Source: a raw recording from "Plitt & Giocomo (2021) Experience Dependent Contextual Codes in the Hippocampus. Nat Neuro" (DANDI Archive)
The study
Head-fixed mice run virtual linear tracks whose appearance is blended between two extremes (morph 0 and 1) while hippocampal CA1 is imaged. Rare morph mice trained largely on the extremes; frequent morph mice saw all blends equally often. The collection was made to ask how prior experience affects the way CA1 represents position and context.

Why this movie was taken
One of many sessions, not chosen for its content. Awake male rare morph mouse R2 (CaMKII-cre), running for rewards. Two-photon imaging of the CA1 pyramidal cell layer through a cannula; excitatory neurons express GCaMP6f, brighter as calcium rises with firing. Left: fluorescence. Right: same field, rise above each pixel's clip median divided by local noise; active cells are bright spots, fine speckle is noise. Clip 0-44.95 s, 140 frames, about 0.32 s apart, each averaging 5 raw frames, then smoothed over neighbouring frames, so fast events are blurred. Rigidly aligned; no bleaching correction. Scale not recorded. Laps: 110 (morph 0.25) 2.8-15.3 s; 111 (morph 0) 26.1-39.3 s; 112 (morph 0.5) from 40.8 s. Reward 33.1 s. Licking 5.8-12.0, 28.5-36.2, 43.2-44.9 s. Slowest running about 10-14 and 32-36 s.

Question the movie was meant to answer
Which cells in the field become active, when, and does activity relate to track position, lap, running or reward?

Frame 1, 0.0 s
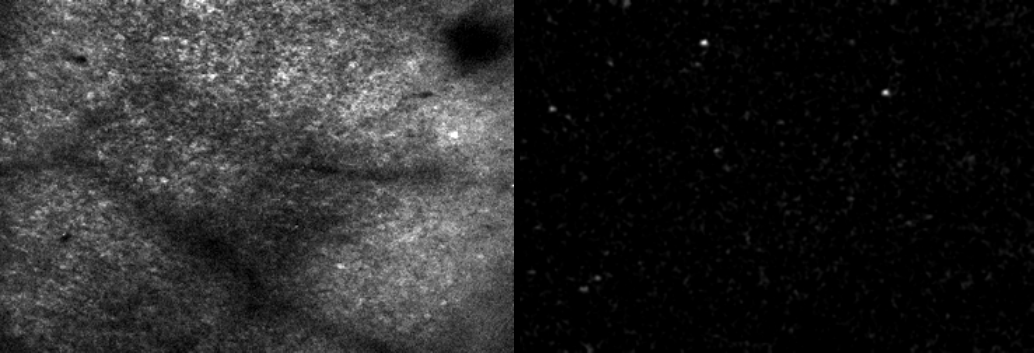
The pyramidal cells of hippocampal CA1 lie here in a dense sheet, seen through their GCaMP6f. When one fires, especially in a burst, calcium enters through voltage-gated channels and the indicator brightens, then fades over several hundred milliseconds or more, so each spot reports recent firing rather than single spikes. The dark branching bands and round void are probably blood vessels or their shadows, where labelled cells are hidden or absent.

In other CA1 recordings, excitatory input from CA3 and entorhinal cortex, held in check by local interneurons, leaves most pyramidal cells quiet while a few fire at particular places. Context can shift or silence those place fields (remapping). This mouse was trained mainly on the two extreme tracks, so the experiment asks whether blended tracks recruit an ensemble learned for one extreme or something intermediate.

Lap 110 has not yet begun, and activity is sparse: two cells stand clearly above their own medians, with a few weaker candidates, including faint ones in the close-up area that cannot yet be told from noise. A cell bright in raw fluorescence near the void shows no matching strong rise, so it probably has high resting signal or expression. One frame cannot tie the active cells to position, running or reward.

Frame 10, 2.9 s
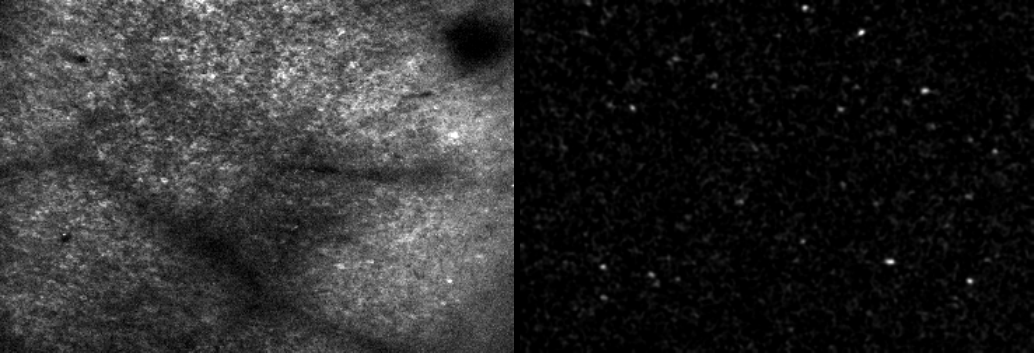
CA1 activity passes from one small set of pyramidal cells to another as lap 110 begins. The two cells active at the start fade within about a second. One cell on the far side of the field from the void brightens steadily, peaks near 1.0-1.3 s, and is back near its median by 2.6 s, a course that fits a burst of firing followed by calcium clearance and slow GCaMP6f decay. Several of the weak candidates at 0 s, including this one, were real cells whose calcium was starting to rise.

By 2.6 s a new, scattered group is active, and more cells join at 2.9 s, with little overlap with the first set. Such turnover would fit place cells firing in sequence, but spontaneous or running-related firing is equally possible. Temporal smoothing blurs whether the new group began just before or at the lap start (2.8 s). Its return at the starts of laps 111 and 112 would favour a track-start signal.

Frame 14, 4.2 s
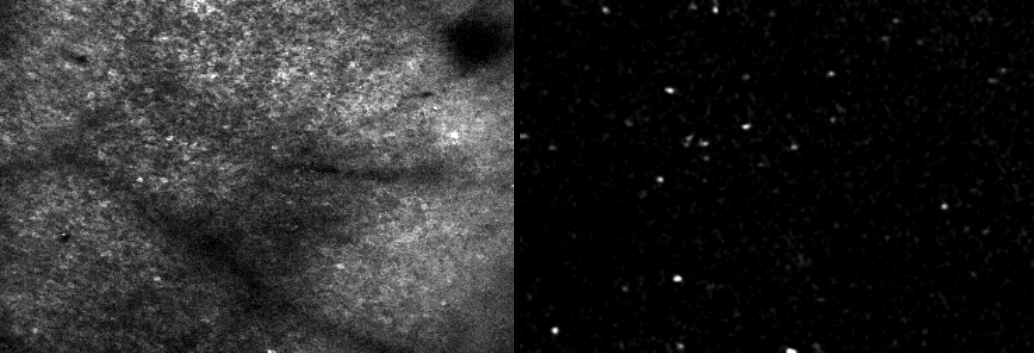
CA1 hands activity through overlapping sets of pyramidal cells as the mouse moves through the first part of lap 110. Most of the cells active at lap start return near their medians by about 3.6 s. Two others overlap in time: the one nearer the void is brightest at 3.2-3.6 s, while the second climbs to its peak around 3.6 s, stays bright at 3.9 s and is nearly gone by 4.2 s. By then a larger group is active, including two cells also bright in raw fluorescence; a few had started rising at 3.6-3.9 s.

Staggered rises fit place cells firing in turn, each probably released from inhibition as its preferred inputs arrive, and the scatter of successive cells fits the weak topography of place fields known in CA1. But turnover also occurred before the lap, so running or elapsed time could drive it. Licking has not begun, so it cannot explain these rises, though reward anticipation could. The test is whether the same order returns on lap 111.

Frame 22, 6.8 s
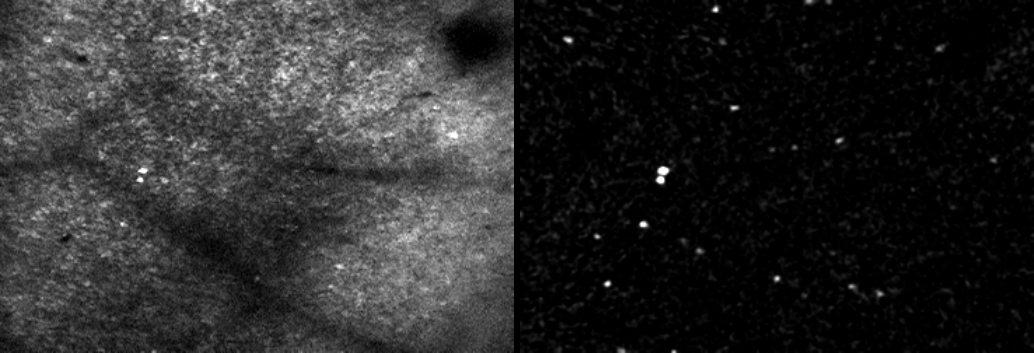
CA1 keeps one pyramidal cell active while others around it turn over. Already dim at 4.2 s, this cell is bright by 4.5 s and stays so through 6.8 s. That outlasts most of the others and is longer than GCaMP6f decay after one brief burst would readily explain, so it probably keeps firing, as in a broad place field. Most of its companions fade; one near the void is bright around 5.2-5.8 s, then is nearly gone by 6.5 s.

Between 5.8 and 6.5 s a cell right beside the persistent one switches on and also becomes very bright. Their separate onsets point to two cells; neighbours can have unrelated fields in CA1. Another nearby cell strengthens at 6.8 s.

Licking starts at 5.8 s with no recorded reward, so it probably reflects expectation. It cannot have started the persistent cell, but could accompany the later ones, as could position. The streaky background at 6.5-6.8 s may be residual motion, so faint spots there are unreliable.

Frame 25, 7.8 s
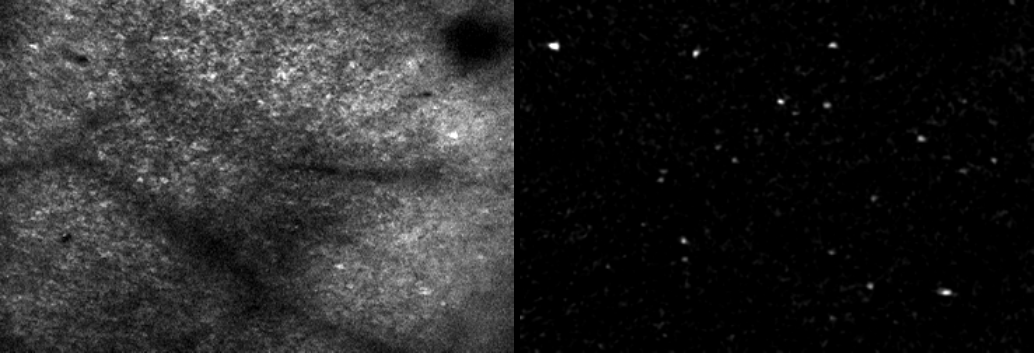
CA1 shuts down the long-active pair and their bright neighbour and recruits a new, scattered group. The adjacent cells are both strong at 7.1 s. One is dimmer by 7.4 s while its partner still holds, and both are close to their medians by 7.8 s, with the third cell fading alongside. Having started apart, they end nearly together, as overlapping place fields with a similar far edge would; shared inhibition is another possibility. The fall over about half a second probably reflects calcium clearance and slow GCaMP6f decay after firing stopped.

Another cell near the pair peaks around 7.4 s and is already weakening at 7.8 s. Meanwhile, one at the edge of the field farthest from the void is faint at 7.1 s and bright from 7.4 s, and another on the void's side builds more gradually to 7.8 s.

Licking continues throughout, so licking alone does not keep the pair firing. Changing position remains a good explanation, but elapsed time or reward expectation could also drive this turnover.

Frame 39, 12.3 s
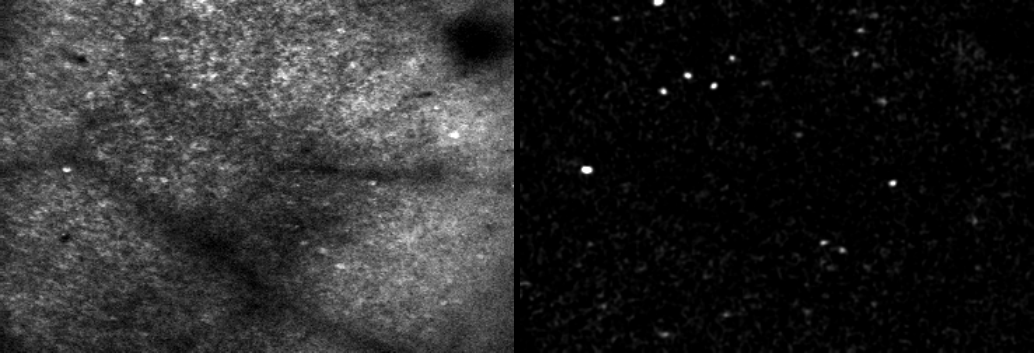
CA1 recruits its broadest set of this stretch around 9.4 s, then falls to a few active pyramidal cells by 11.6 s. The far-edge cell bright at 7.8 s is back near its median by 8.4 s, and most of the cells active at 9.4 s have faded by 10.7 s. This thinning overlaps the slowest running, so weaker locomotion-related drive or slower passage through place fields could explain it. One slow-down cannot separate these from position.

One cell on the side away from the void is bright at 9.4 s, weak at 10.7 s, then returns even brighter through 12.3 s. GCaMP6f decay cannot produce a second rise, so it probably fired again. Another cell switches on at 11.0 s, peaks near 11.3 s and is still bright at 12.3 s, so it too probably kept firing as the mouse moved slowly.

By 12.3 s a loose group is newly active, about when licking stops (12.0 s). With no reward recorded, that could reflect position, abandoned expectation or a brief synchronous event, whose finer timing is blurred here.

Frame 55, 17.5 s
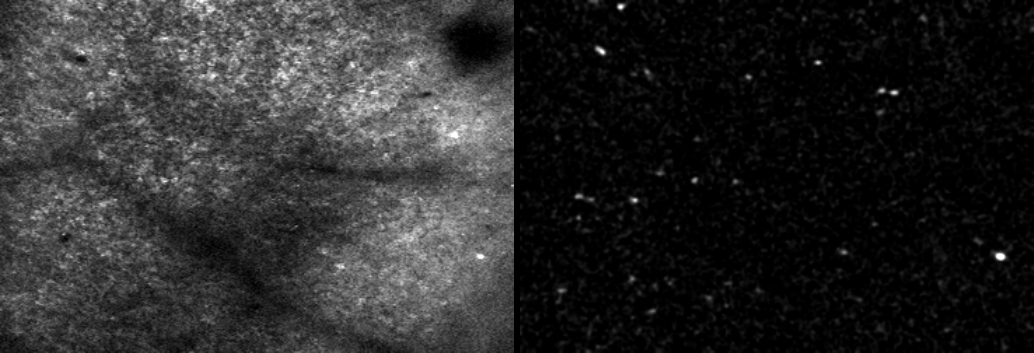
CA1 thins but does not fall silent late in lap 110, then recruits more pyramidal cells around the lap's end. The loose group seen at 12.3 s fades almost together by 13.3 s, which modestly favours a brief shared event, though similar place-field edges could also do this. Three other scattered cells peak at 13.3-13.6 s and are faint by 14.2 s, when another is climbing, so firing keeps moving between cells. Roughly 3-6 cells are clearly active then, against about 16 at 9.4 s. The slowest stretch of this lap (10-12 s, about 12 cm/s) still held about 5-10, so slow running alone does not set the number.

Across the lap end (15.3 s), two neighbouring cells hand over: one is bright from 14.9 to 15.8 s, its partner is rising at 15.8 s, and by 16.5 s only the partner is strong. Another cell is very bright at 15.5-15.8 s but absent at 14.9 and 16.5 s, so it probably fired a brief burst near the lap end.

At 17.5 s a new scattered set is active between laps, so CA1 firing here does not require an ongoing lap. Lap 111's end can test whether any of these cells mark this transition.

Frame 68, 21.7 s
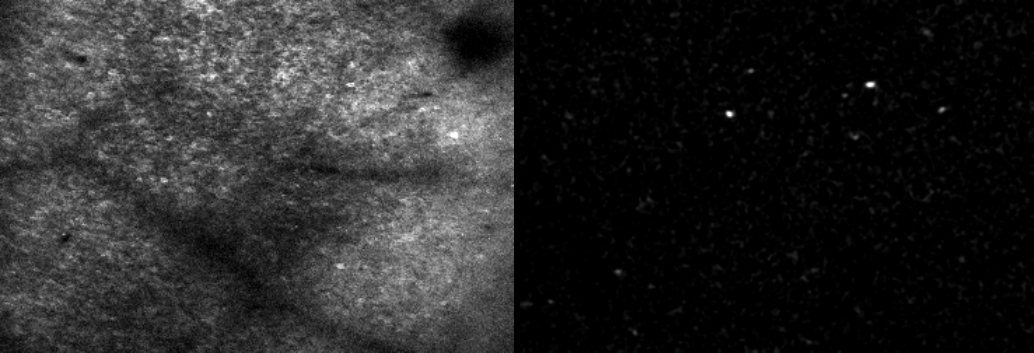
CA1 thins to near silence between laps, then recruits two new pyramidal cells. The 17.5 s group mostly fades by 18.1 s, when another set is active, including two cells clear only at that moment, a timing that suggests brief bursts. One cell, already faint at 17.5 s, is bright from 18.1 to 19.4 s, weaker at 20.4 s and gone by 21.0 s. That probably needed repeated firing, since GCaMP6f decay after one brief burst should be shorter. Two neighbours on the side away from the void overlap, but the lower outlasts the upper.

No lap or licking accompanies this, so sustained firing needs neither; elapsed time, running or spontaneous activity could drive it. The long gap after an unrewarded lap may be a timeout, though the record does not say so.

Near silence at 21.0 s falls outside the slowest-running periods, weakening the suggested link between quiet and slowing. By 21.7 s two new cells are bright, so the lull is brief.

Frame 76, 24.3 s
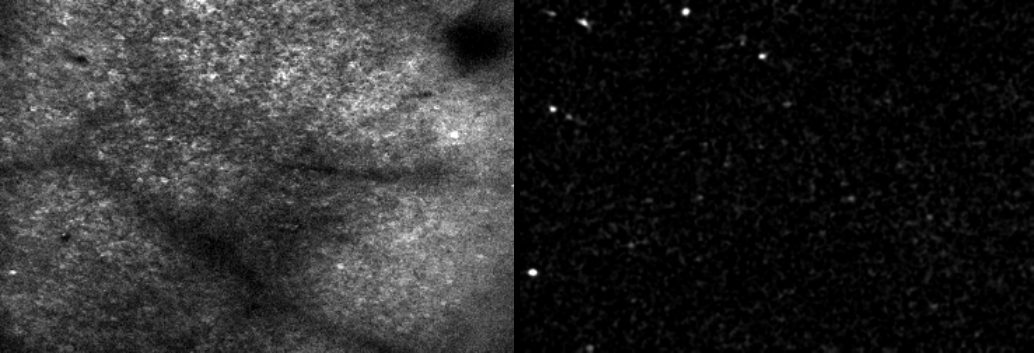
CA1 rebounds from its lull by activating a scattered group, then hands activity to a different set before lap 111 begins. One of the two cells bright at 21.7 s is already weaker at 22.0 s, while the other strengthens and several more rise with it, a cluster that could be a brief shared event. Most are fading by 22.6-23.0 s.

A cell beside the dark vessel-like band is just appearing at 22.0 s, very bright from 22.6 to 23.3 s and faint by 23.9 s, as expected for a strong burst or short run of firing followed by slow indicator decay. A cell nearer the void is brightest at 23.3 s, then gone.

By 24.3 s the strongest cells lie mostly away from the void, including one at the far edge that also brightens in raw fluorescence. One of them is the cell that peaked at 1.0-1.3 s, so it has now fired about 1.5-2 s before two lap starts; its neighbour, weakly active at 0.6 s, also fires again here, at 23.3-23.6 s. This hints that the run-up to a lap recruits some of the same cells, although most of this turnover has no counterpart earlier. Sequential activity outside laps and licking still means that a sequence alone is not evidence for track position.

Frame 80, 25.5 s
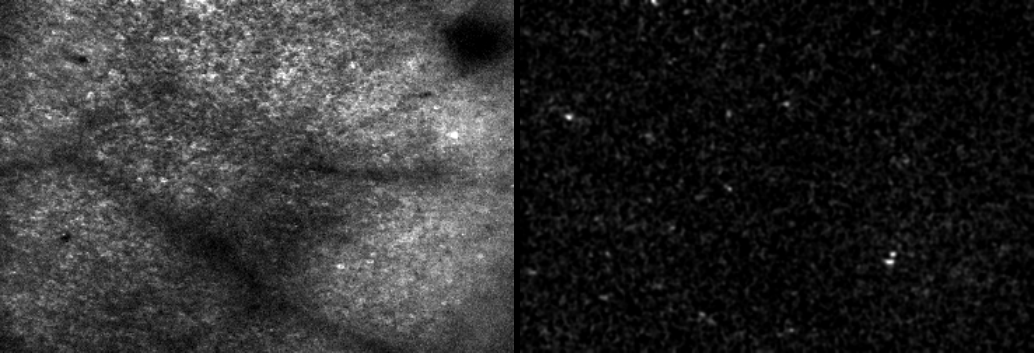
CA1 quiets again just before lap 111, as most of the group active at 24.3 s falls away and a tight pair of bright spots switches on. Much of that group, including the far-edge cell, holds at 24.6 s and is dim by 24.9-25.2 s, so these cells end nearly together. That is consistent with a brief shared event or a common loss of drive. One neighbour breaks the pattern: active at 23.6 s and weaker at 24.3 s, it rises again to its brightest at 25.2 s as the cell beside it fades, so it probably fired a second time.

The pair, on the void's side of the field, is absent at 25.2 s and strong at 25.5 s, a jump that suggests vigorous bursting. One member of the pair was also bright at 2.3-2.9 s, around the start of lap 110, while the other stayed at its median then, so these are probably two neighbouring cells rather than two parts of one. That member begins about half a second before the lap start in both cases (26.1 s here), so it is unlikely to be triggered by the start itself; the run-up to the track, seen or run through, is a better candidate. Activity on this side also supports reading the earlier spatial bias as chance.

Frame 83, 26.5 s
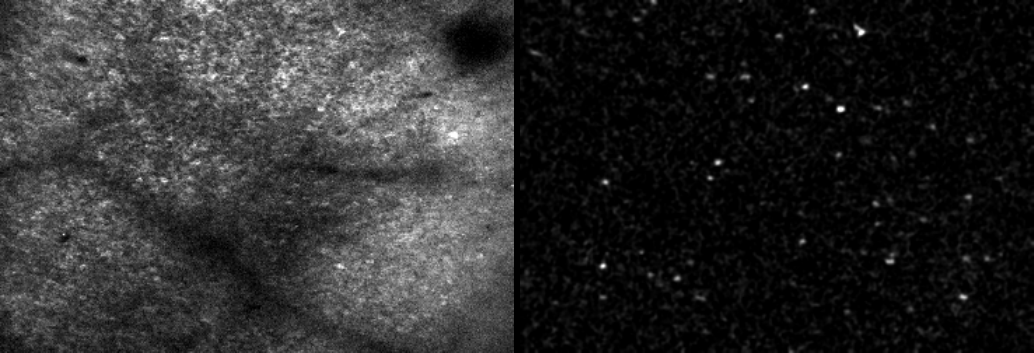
CA1 recruits a broad, scattered group of pyramidal cells as lap 111 begins, while the pair that switched on beforehand shuts down. Both members of the pair strengthen by 25.9 s, stay strong at 26.2 s and are dimmer by 26.5 s. They share this time course, but only one of them fired at the start of lap 110, so they probably are two cells with partly shared input. The fall suggests firing stopped around the lap start (26.1 s), leaving calcium clearance and indicator decay.

Among the new cells, one near the void is clear at 26.2 s and brighter at 26.5 s, also showing in raw fluorescence; another strengthens sharply from 26.2 to 26.5 s. Far from the void, two close neighbours again hand over.

Three of the cells now at their peak, scattered across the field, were also at or near their peak about 0.4 s into lap 110. So part of the same ensemble opens both laps, at roughly 35-40 cm along the track, as place cells with fields near the start would. The morphs differ only modestly (0.25 and 0), so a shared map is plausible, but elapsed time since the start or running would give the same match.

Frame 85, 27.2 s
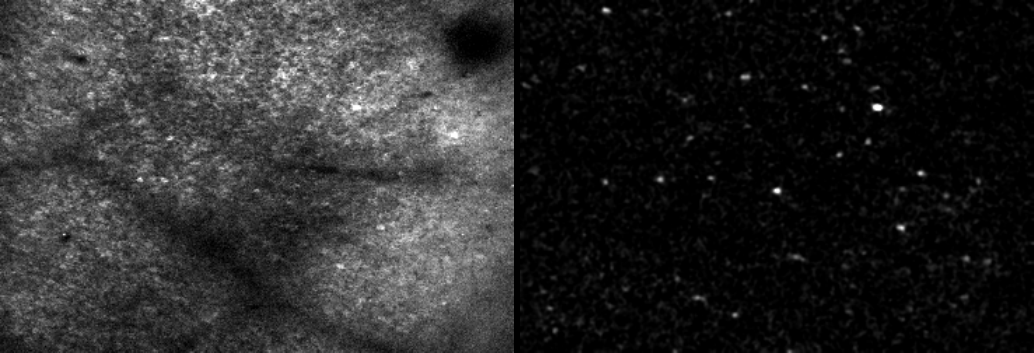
CA1 replaces its lap-start group with new pyramidal cells about a second into lap 111. Two cells on the void's side of the field show the handover. The one farther from the void is strong through 26.8 s and nearly gone by 27.2 s. The one nearer the void is faint at 26.5 s, very bright at 26.8 s and brightest at 27.2 s, when it also stands out in raw fluorescence, which fits vigorous bursting. Others briefly strengthen at 26.8 s and then fade, while several more, on both sides of the dark vessel-like bands, become clear only at 27.2 s.

These staggered rises argue against a single synchronous event at the lap start. Part of the order of lap 110 now repeats: the void-side cell that peaked at 3.2 s gives way, as before, to the cell that peaked at 3.6 s, which here is brightest at 26.8 s, and a third that was weakly active about 1.1 s into lap 110 rises about 1.1 s into this lap. A repeated order favours place cells firing in turn as the mouse enters the track over spontaneous turnover. Licking begins only at 28.5 s, so it cannot drive them. The mouse ran similarly at both starts, so time since the start remains an alternative to position.

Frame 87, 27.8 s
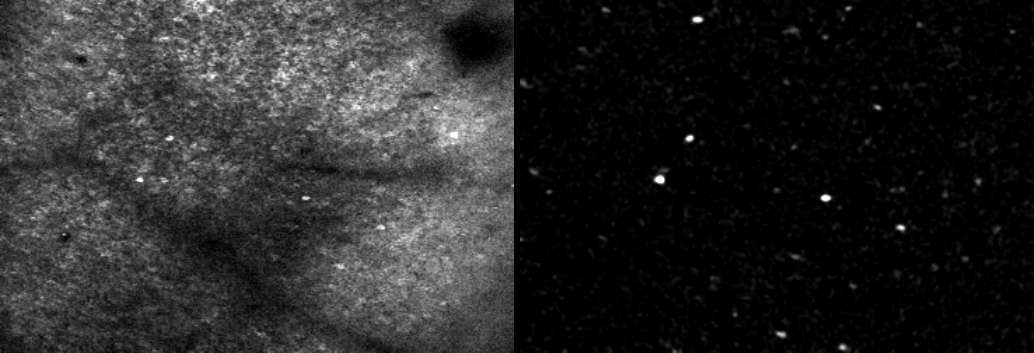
CA1 passes activity to another set of pyramidal cells before licking begins, with overlapping rises and falls rather than a single shared event. The cell near the void, so strong at 27.2 s, is still bright at 27.5 s but faint by 27.8 s, as expected once a burst ends and calcium clears while GCaMP6f decays. A cell between the dark vessel-like bands fades over the same interval, while another a short distance toward the void is first clear at 27.5 s and very bright by 27.8 s.

The weak rises at 27.2 s had different fates. Two cells on the side away from the void brighten sharply by 27.5 s and hold, also standing out in raw fluorescence, so they probably kept firing; several others vanish. A far cell appears strongly only at 27.8 s.

The brightest of the two holding cells is the long-active cell of lap 110, which came on at 4.2-4.5 s, about 100 cm along the track; it comes on now at about 85-110 cm. Its close partner on lap 110 stays nearly dark. The return of this cell at the same stretch of a second lap, before any licking, makes a broad place field its likeliest explanation, though time since the start still fits.

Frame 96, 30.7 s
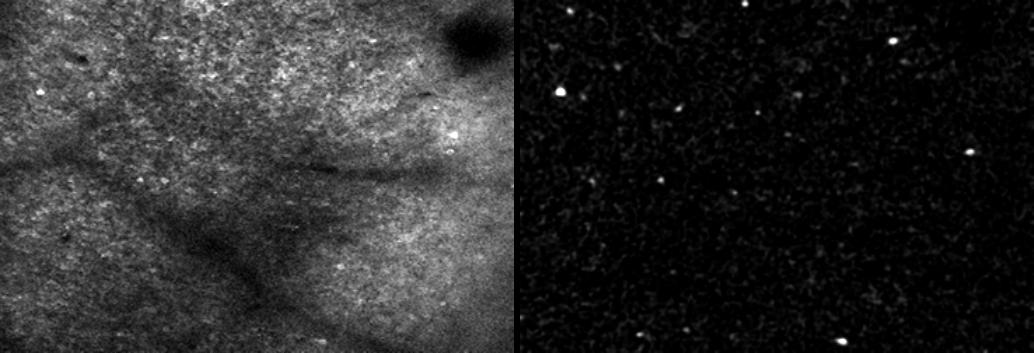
CA1 hands activity on again as licking begins (28.5 s), but its cells keep individual time courses. Of the two cells that held together at 27.8 s, one is gone by 28.5 s, while the other, the long-active cell of lap 110, stays bright to 29.1 s, vanishes at 29.8 s and returns at 30.4 s. That return probably reflects renewed firing, since decay cannot reverse, although a brief focus shift during licking could mimic the gap. Its activity again spans roughly 90-280 cm, much as on lap 110.

A scattered group, including two close spots beside a dark vessel-like band, is clear at 28.8-29.1 s and gone by 29.8 s; one of that close pair also fired on lap 110 near the same point (about 200 cm), its neighbour did not. One far-edge cell instead builds from faint at 28.5 s to its peak at 29.8 s, a slow ramp suggesting accumulating spikes. As it fades, a neighbour, barely visible at 29.8 s, becomes very bright by 30.4 s; two cells on the void's side join at 30.7 s.

Reward comes only at 33.1 s, so it cannot drive these rises. Licking or anticipation could contribute to some, but their different timings under continuous licking, and the cells returning at matching positions, fit changing position better.

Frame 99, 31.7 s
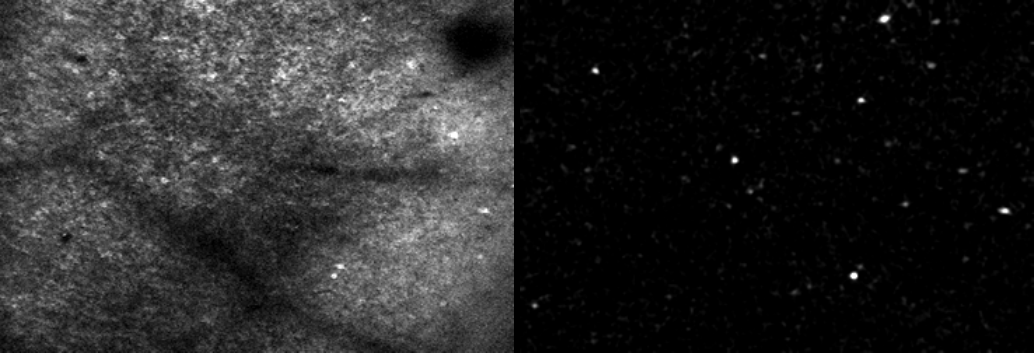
CA1 replaces its mid-lap group with a new scattered set of pyramidal cells, about 1.5 s before reward and as the mouse nears its slowest running. The far-edge cell so bright at 30.4-30.7 s is still clear at 31.0 s and gone by 31.4 s, while a cell near the void lingers, weaker, at 31.4 s before fading, so the old group does not end in one step.

The new cells also start at different times. One is already clear at 31.0 s, strongest at 31.4 s and weaker by 31.7 s. Two others, barely visible at 31.0 s, are very bright at 31.4 s and hold, which suggests vigorous bursts or continued firing. Another two, one beside the void and one far from it, become strong only at 31.7 s.

Reward (33.1 s) has not arrived, so its delivery cannot drive this turnover. Place fields near the reward site fit; other work also describes CA1 cells tuned to reward approach. Slowing or anticipation remain alternatives. Persistence through reward delivery would favour reward-related firing, though not prove it.

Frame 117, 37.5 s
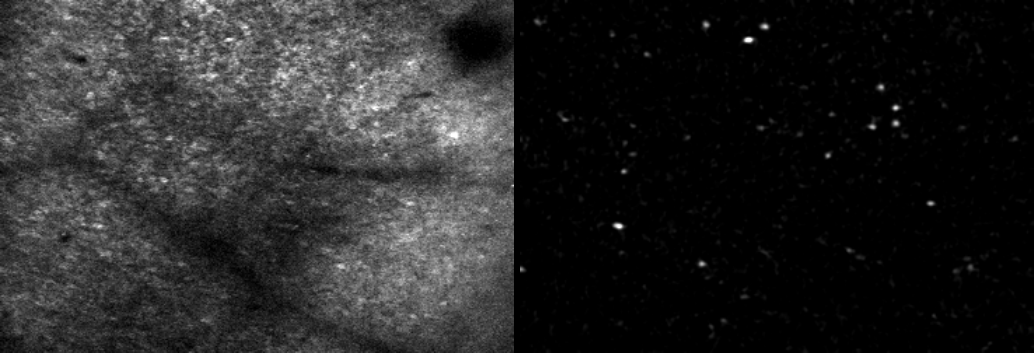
CA1 keeps passing activity on through reward, then empties while the mouse is still nearly stationary, and recruits new pyramidal cells as slowing ends. Most of the strong group of 31.7 s is dim by 32.7 s, before delivery at 33.1 s. But others replace it from 32.0 s, and three of these also fired on lap 110 at about 320-345 cm, where no reward came. Position or approach therefore explains them better than delivery.

Several more cells peak at 33.0-33.3 s and most are faint by 34.0 s; smoothing hides whether they began just before or with reward. Others follow at 33.6-34.6 s, some holding for about a second, so reward brings a relay rather than a lasting, broad response. Spots at the void's edge at 33.6 s may reflect motion. The recorded position stays near 351 cm meanwhile, so changing position alone cannot drive this later turnover; reward consumption or elapsed time could.

By 35.6 s the field is nearly silent although licking continues. Scattered cells return at 36.2-36.5 s, and by 37.5 s a largely different set is active, including a loose cluster near the void. Slowing does not simply silence CA1: it was busy at 32-34 s, when running was slowest (about 5 cm/s).

